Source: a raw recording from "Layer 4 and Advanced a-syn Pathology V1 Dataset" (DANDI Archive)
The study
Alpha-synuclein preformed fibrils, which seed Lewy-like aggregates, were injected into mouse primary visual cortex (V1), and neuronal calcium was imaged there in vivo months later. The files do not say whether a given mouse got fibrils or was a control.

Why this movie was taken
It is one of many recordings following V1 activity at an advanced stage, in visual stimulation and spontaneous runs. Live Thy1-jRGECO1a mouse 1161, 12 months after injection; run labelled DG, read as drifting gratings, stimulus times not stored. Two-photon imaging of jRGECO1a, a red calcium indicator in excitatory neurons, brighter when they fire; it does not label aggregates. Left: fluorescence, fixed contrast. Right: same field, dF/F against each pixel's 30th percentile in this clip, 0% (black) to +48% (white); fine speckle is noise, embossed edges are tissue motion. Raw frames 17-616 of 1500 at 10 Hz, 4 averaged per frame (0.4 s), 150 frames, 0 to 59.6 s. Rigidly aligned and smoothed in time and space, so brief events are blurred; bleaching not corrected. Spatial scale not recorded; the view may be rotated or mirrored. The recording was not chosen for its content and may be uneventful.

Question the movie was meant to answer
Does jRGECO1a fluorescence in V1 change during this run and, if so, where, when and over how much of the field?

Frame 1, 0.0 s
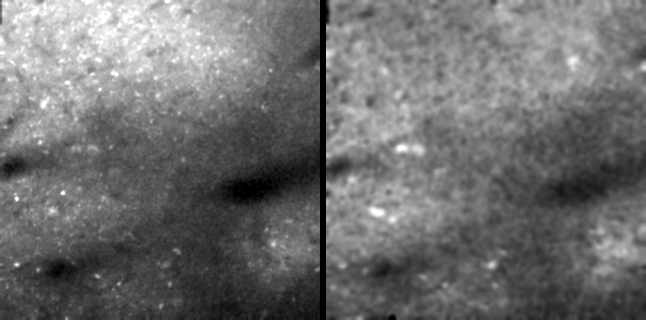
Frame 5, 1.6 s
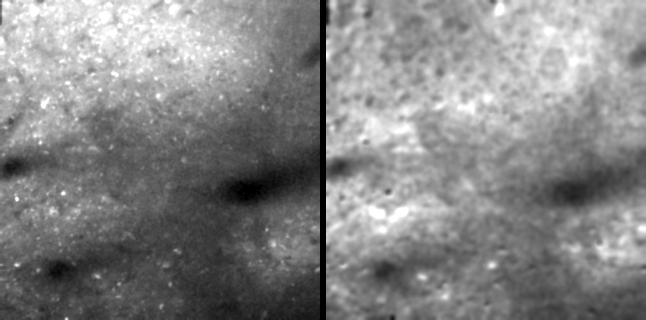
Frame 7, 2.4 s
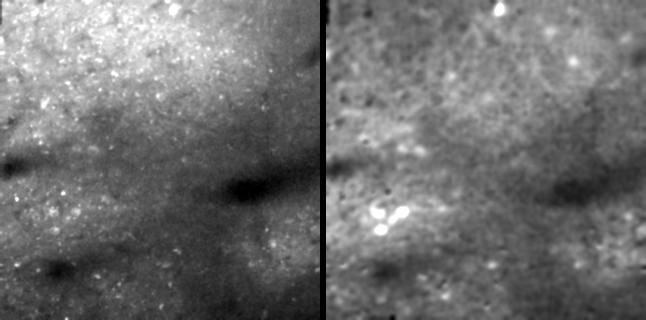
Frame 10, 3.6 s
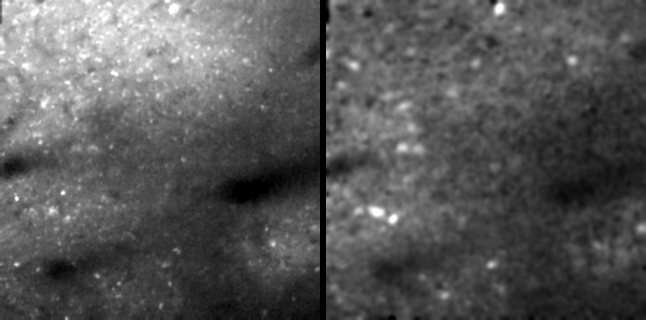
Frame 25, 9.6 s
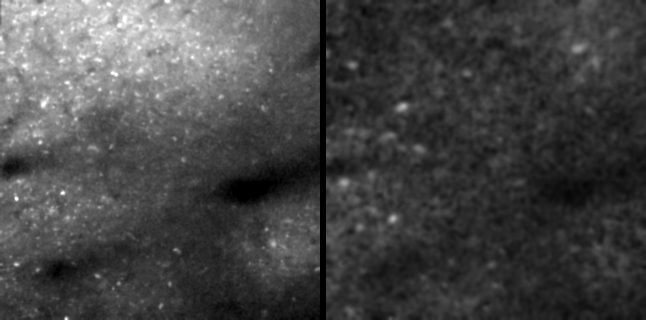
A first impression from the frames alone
Neuropil surges keep nearly the same phase on a 4 s grid for the whole minute. Seen: the larger surge peaks listed in the notes (1.6, 4.8, 8.0, 13.2, 16.4-16.8, 21.2, 25.6, 28.8, 37.6, 40.4, 44.8, 48.8, 53.6, 56.4 s) fall mostly 0 to 1.6 s after a multiple of 4 s; the small 10.4 s wave does not. This is stronger than a typical 4 s interval, because individual intervals vary from about 3 to 5 s without the error accumulating. Established: an internal oscillator with variable intervals usually drifts in phase, whereas responses to a timed stimulus jitter around a fixed clock. Inference: an external clock, probably the grating cycle, paces the network, with arousal changing size and latency. Peaks were picked by eye from smoothed frames, so chance alignment is possible.

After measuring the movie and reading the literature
Visual cortex surges follow a steady four-second beat
Diffuse activity in a mouse's visual cortex swells about every four seconds and mostly keeps time with a fixed clock for a minute; the same beat is clear in 3 of 4 runs labelled as visual stimulation and in neither of 2 runs without it, which is what ordinary responses to a repeating stimulus would look like.

The decisive test cannot be run: stimulus times are not stored and only 60 of 150 s are available. What follows supports a clock, and identifies it only by inference.

The rhythm is there. Field-averaged fluorescence swings by 4-18% per cycle and its peaks match those picked by eye. The best period is 3.97 s, and 14 of 15 cycles fall within a quarter cycle of the mean phase. Disagreement between cycles does not grow with separation, and shuffling the reader's intervals seldom gives such alignment (p = 0.0025 at 4 s, 0.016 with a free period).

It is looser than the reader suggests. One interval is 8.8 s, the 32 s cycle has no clear surge, the phase slides by 0.3 s, and using every small peak the free-period test fails (p = 0.13). An autoregressive surrogate gives p = 0.12 for any 3-6 s peak. This clip alone is not conclusive.

The other movies carry the case. The rhythm is clear in 3 of 4 DG runs, from two mice, weak in the fourth, which prefers 5.14 s, and absent from 2 of 2 spontaneous runs, one from the same mouse. With the period left free, the four DG runs agree on 3.98 s (p = 0.0015), and the three without this movie do too (p = 0.011). The two other mice alone reach only p = 0.09. An added rhythm of similar size would have been the top period in about six of ten placements in the same-mouse spontaneous run, and in nearly all in the other.

Instrumental causes fit poorly. A laser fluctuation would scale fine texture, which barely changes; uniform monitor light would leave the coarse brightness pattern unchanged, but it scales. Spontaneous activity has the same profile, as expected of diffuse neuropil. Removing lateral motion leaves the rhythm. A minor light leak and axial motion are not excluded.

A regular internal oscillator remains possible, because one with 5-10% interval variation could hold phase this well, but it would have to share its period across mice and vanish without stimulation. The likeliest reading is a stimulus cycle of about 4 s driving a variable neuropil response. Arousal as the source of variability was not tested.

This is ordinary V1 physiology. Grating-driven, coherent and state-dependent neuropil responses are published (PMC5519560), as are stimulus-frequency signals in Thy1-jRGECO1a mice. No source paper was found. Nothing can be tied to synuclein, since injection status is not recorded. What remains is practical: an estimate of an unrecorded stimulus cycle.

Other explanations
1. Internal slow oscillator (about 8%). For: it fits field-wide coherence and skipped cycles, and a very regular one (5% interval variation) would reach R of 0.71 in 88% of simulations, 37% at 10%, 3% at 20%. Against: measured intervals are more variable (CV about 0.3), disagreement does not grow with lag, the period agrees across two mice, and it is absent in 2 of 2 spontaneous runs.
2. Monitor light on the detector at the stimulus period (about 4% as main cause; a minor share possible in this mouse). For: contrast relative to the mean falls as the mean rises (correlation -0.97); regression intercepts of 26 and 15 raw units in mouse 1161. Against: uniform light would give coarse gain 0, observed 0.64-1.05; spontaneous runs show the same contrast fall (-0.94, -0.67); cycle size varies from 0.04 to 0.18. The vessel test is spoiled: 78% of its values sit at the display floor.
3. Laser power or acquisition gain (about 1%). Against: it would scale fine texture with gain 1; observed 0.10-0.31.
4. Motion or focus (about 1%). For: in run 484 shifts carry 6-7% power at 4 s. Against: removing shifts leaves 26-30% of variance at 4 s in the three clear runs. Axial motion was not measured.
5. Chance (about 1%): possible from this clip alone (p up to 0.13), unlikely jointly (p = 0.0015).

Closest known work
PMC5519560 (opened, passages), the nearest: drifting gratings drive strong neuropil calcium responses in mouse V1, more reliable than nearby cells, with trial-to-trial variability coherent over at least 200 um and dependent on brain state. Same: coherent neuropil response of variable size. Differs: OGB/GCaMP6s, known stimulus times, about 2 s cycle, no fibril study. Left as new: only an estimate of this dataset's unrecorded cycle, about 4 s.
PMC6181368 (opened, passages): Thy1-jRGECO1a V1 cells respond to gratings with a component at the 1 Hz grating frequency. Differs: single cells, healthy mice.
PMC8643497 (opened, passages): fibril-seeded mice show raised activity and, during whisking, raised synchrony in somatosensory cortex. Differs: area and stimulus; no 4 s rhythm.

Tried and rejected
- Locking of all automatic peaks: weaker than for the reader's chosen peaks.
- Repeated fine-scale pattern across cycles, as an orientation sequence would give: none; negative values at lags 1-2 come from detrending.
- Common phase from run start across DG runs: not found.
- Vessel test for monitor light: spoiled by the display floor; replaced by the coarse/fine gain test.
- Period agreement using only the two other mice: suggestive, not significant (p = 0.09).
- The reader's proposed test on all 1500 raw frames could not be run; a later part of a sister run (484) was used instead.

